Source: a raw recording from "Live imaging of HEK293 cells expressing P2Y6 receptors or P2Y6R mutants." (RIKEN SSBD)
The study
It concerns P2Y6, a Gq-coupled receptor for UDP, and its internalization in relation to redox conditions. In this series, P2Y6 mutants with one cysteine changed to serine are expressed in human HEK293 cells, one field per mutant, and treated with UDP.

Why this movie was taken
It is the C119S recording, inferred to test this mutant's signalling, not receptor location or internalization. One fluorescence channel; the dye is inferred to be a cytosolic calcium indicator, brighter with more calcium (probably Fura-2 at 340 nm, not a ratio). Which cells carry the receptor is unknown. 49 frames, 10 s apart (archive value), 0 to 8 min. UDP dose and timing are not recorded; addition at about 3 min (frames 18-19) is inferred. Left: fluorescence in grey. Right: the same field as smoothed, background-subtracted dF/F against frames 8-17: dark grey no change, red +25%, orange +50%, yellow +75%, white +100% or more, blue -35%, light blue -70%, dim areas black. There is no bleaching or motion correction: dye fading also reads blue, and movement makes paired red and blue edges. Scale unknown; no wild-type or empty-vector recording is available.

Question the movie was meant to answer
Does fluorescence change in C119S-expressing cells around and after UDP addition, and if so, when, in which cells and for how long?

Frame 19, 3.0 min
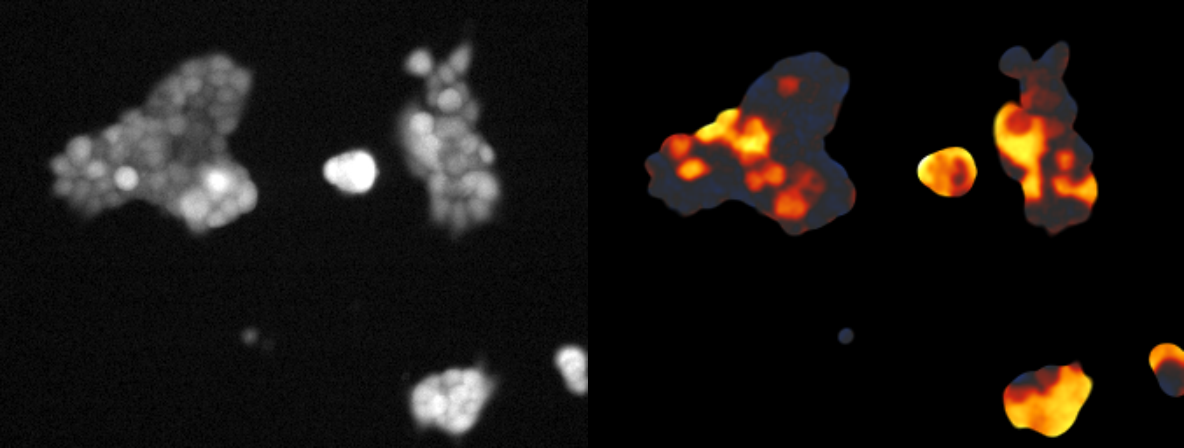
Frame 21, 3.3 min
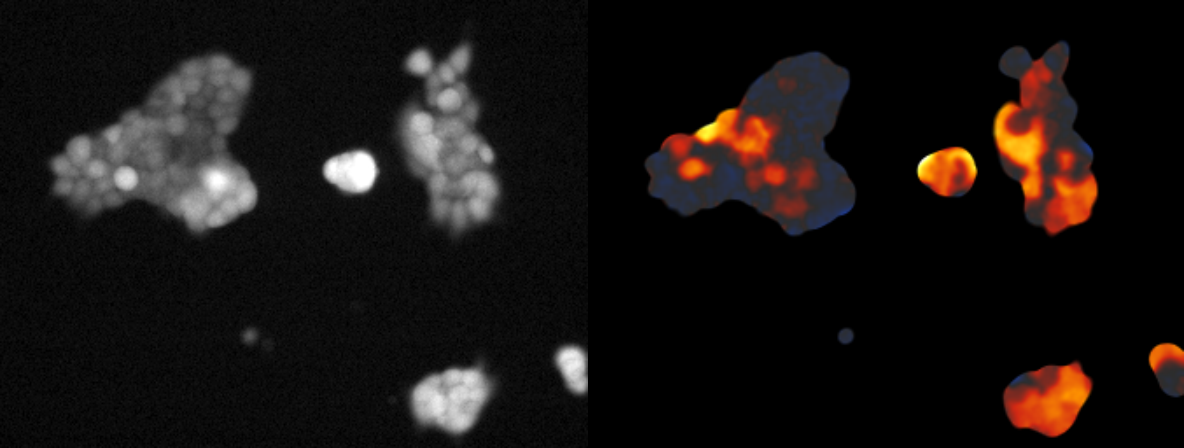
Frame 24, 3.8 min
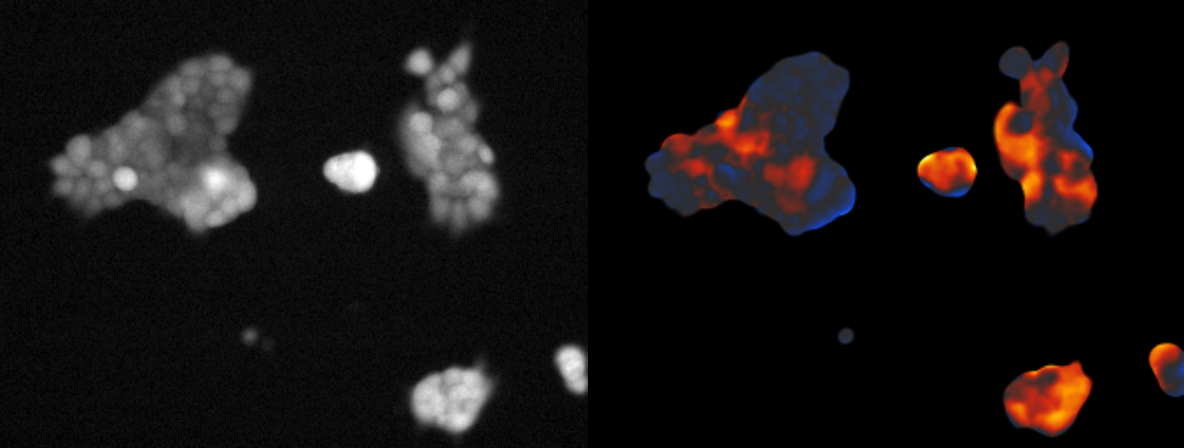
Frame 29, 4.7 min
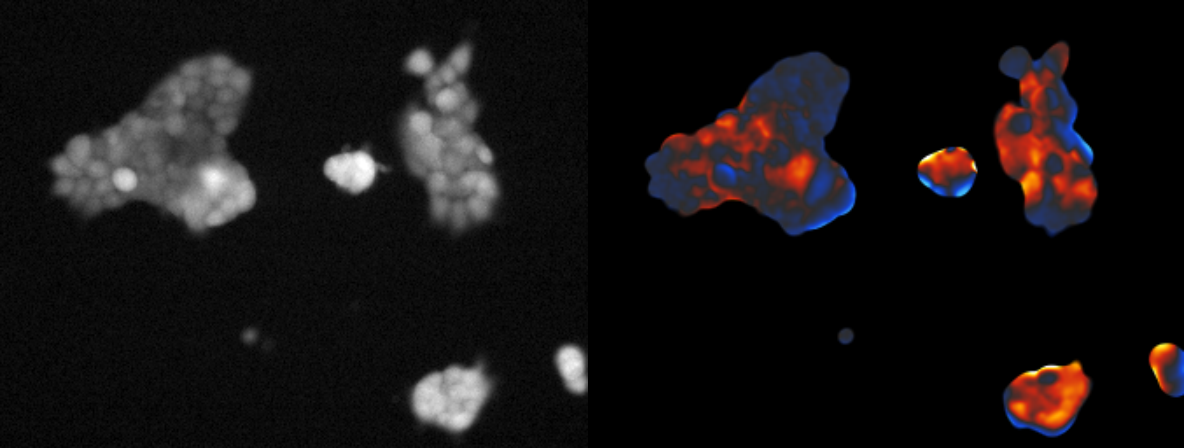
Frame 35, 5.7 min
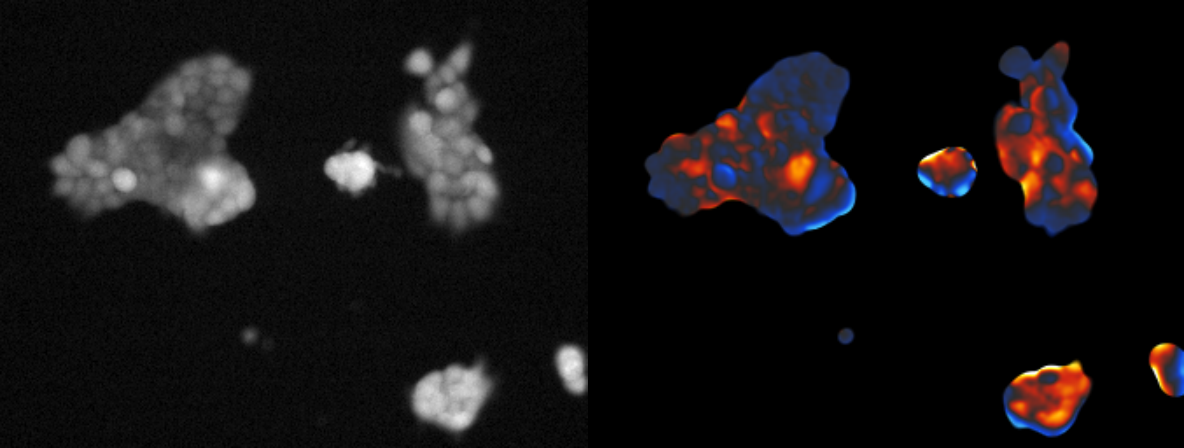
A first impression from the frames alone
Separate cells start calcium pulsing in step, then drift to their own phases. Seen: three places in the large colony peak together at 3.0, 3.3 and 3.7 min. By 4.0-4.5 min the notch cell and its margin neighbour peak on different frames, and the lower cluster's rim cell is in opposite phase. Opposed phases rule out lamp flicker. Established: IP3-receptor feedback can make each cell oscillate independently. Inference: UDP arrival resets many independent clocks at once, and their different periods then pull them apart, so these neighbours do not seem coupled strongly enough to stay in step. Only a few cells are followed, and 10 s sampling barely resolves the cycle.

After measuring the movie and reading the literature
Calcium pulses start together, then fall out of step
In three mutant receptor recordings, 34 of 38 pulsing cells had their first calcium peak on the same frame, at about the inferred time of UDP addition, and the group was out of step within one or two pulses, probably because each cell pulses at its own rate.

The causes cannot be tested here: there is no blocker, no faster imaging and no record of when UDP arrived. What can be tested is timing.

P2Y6 couples to Gq, so UDP should raise IP3 and release stored calcium, and HEK293 cells driven this way often pulse. In the C119S field seven spots met the oscillator criterion. In the four named cells frame-to-frame variation rises from 0.007-0.012 to 0.18-0.36, while five silent spots stay flat. The pulsing foci are compact with no spill into dark background, and the non-responding C177S shows none. Registration, linearisation and averaging did not create the pulses: raw, unregistered, small-ROI traces agree. The 10 s sampling, however, lies at half the pulse period, so true periods may be slightly below 20 s.

The reader's description holds. Three cells in the large colony peak together on frames 19, 21 and 23. The left cell then slips and opposes the notch cell by frames 25-30 (r = -0.91); the lower cluster's rim cell is out of step from its second pulse. Across three movies 34 of 38 oscillators first peak on frame 19, yet at frames 21-26 13/21, 126/190 and 41/55 pairs are below r = 0.5. Three cells in step for three pulses are thus a matched subset.

A common start with unequal rates explains this best. In the 23 cells with enough peaks, later peaks extrapolate back to about one frame, and simulated independent clocks match C159S and C148S. C119S does not fit as well: its two colonies run nearly opposed, below the simulated range at frames 21-26. Fixed periods and random intervals cannot be separated. It is a start, not a reset: no C119S cell pulsed beforehand, and pre-active C46S cells viewed did not resume pulsing in step.

The inference that neighbours are too weakly coupled to stay in step fits this movie: 0 of 6 pairs 16-30 px apart keep r above 0.5 at frames 27-34. One closer pair, 14 px apart, holds r of at least 0.96 to frame 43, but may be one cell. It does not generalise: 7/12 such pairs in C159S and 3/7 in C148S do keep step. Against within-colony shuffling, near pairs are better aligned early in C159S and C148S (p = 0.0008, 0.002), not in C119S (p = 0.22), and later only in C159S (p = 0.007). Neighbours there also have more similar periods, so coupling is not shown, although HEK293 cells have gap junctions.

Individual pacing after a common first spike is already described in HEK293 cells under carbachol. The source paper could not be read.

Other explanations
1. Flicker, alternating exposure or export artefact. Five silent spots in the same field are flat, cells are opposed on the same frames, C177S is flat. About 1%.
2. Movement. Shifts up to 0.7 px; unregistered, un-linearised small-ROI traces match (median r 1.00, minimum 0.94). About 1%.
3. Aliasing alone. Identical periods alias identically, so cells that separate differ in period or jitter; aliasing changes rate and sign, not existence. About 5%.
4. Random intervals rather than fixed different periods. Not separable at 10 s; about 25% as main cause, likely contributes.
5. Reset of running clocks. Silent before onset in C119S; in C46S 19 pre-active sites were found, and of the 8 traces viewed seven step up clearly at frame 19 (one barely) and none shows resumed regular pulses. About 5%.
6. Local alignment in C159S and C148S: (a) similar periods in neighbours (|dPeriod| 1.75 v 3.62 s expected, p 0.002; 2.55 v 4.67, p 0.017; C119S p 0.24), from lineage, expression or UDP arrival; (b) gap junctions; (c) one cell counted twice, open for pairs under about 15 px. (a) is preferred, untested.

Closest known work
Nearest: PMC12373179 (opened). HEK293 cells under carbachol: onset triggers an immediate spike, mean intervals vary widely between cells, 'each cell plays at its own pitch'. Same: cell line, Gq/IP3 route, common first spike, individual rates. Left as new: only the receptor/mutant and a direct count of lost phase alignment; passages read do not discuss phase or neighbours.
PMC11817550 (opened): P2Y6R gives spontaneous Ca oscillation in HeLa cells on soft substrate (Fura-2, Aquacosmos); agonist gives a transient rise. Phase not addressed in passages read.
PMC5226819 (opened): model; unequal receptor sensitivity gives unequal frequencies, gap junctions synchronise neighbours. Theory only.
PMC11346430 (opened): HEK293 have endogenous Cx43 and Cx45 junctions, so coupling is possible; calcium phase not tested.
PMC12341962 (opened): heterogeneous oscillations in STIM-knockout HEK293; nothing on phase in passages read.

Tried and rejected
Flicker, movement, saturation, repeated frames and light spill were checked and rejected. Alignment of all oscillators for several pulses: rejected, mean r about 0 without the first peak. Reset of running clocks: not supported.

Withdrawn from my first draft: that neighbours stay in step better than chance in all three movies. Field-wide permutation gave p = 0.007, 0.009, 0.002, but shuffling within colonies gives C119S p = 0.22 (its effect was the difference between two colonies), C159S p = 0.0008, C148S p = 0.002 at frames 21-26; at frames 27-34 p = 0.46, 0.007, 0.12. Against it also: 3/12 and 1/7 near pairs have r < 0 early in C159S and C148S; late, 3/6, 3/12 and 3/7. Coupling versus similar periods is unresolved.

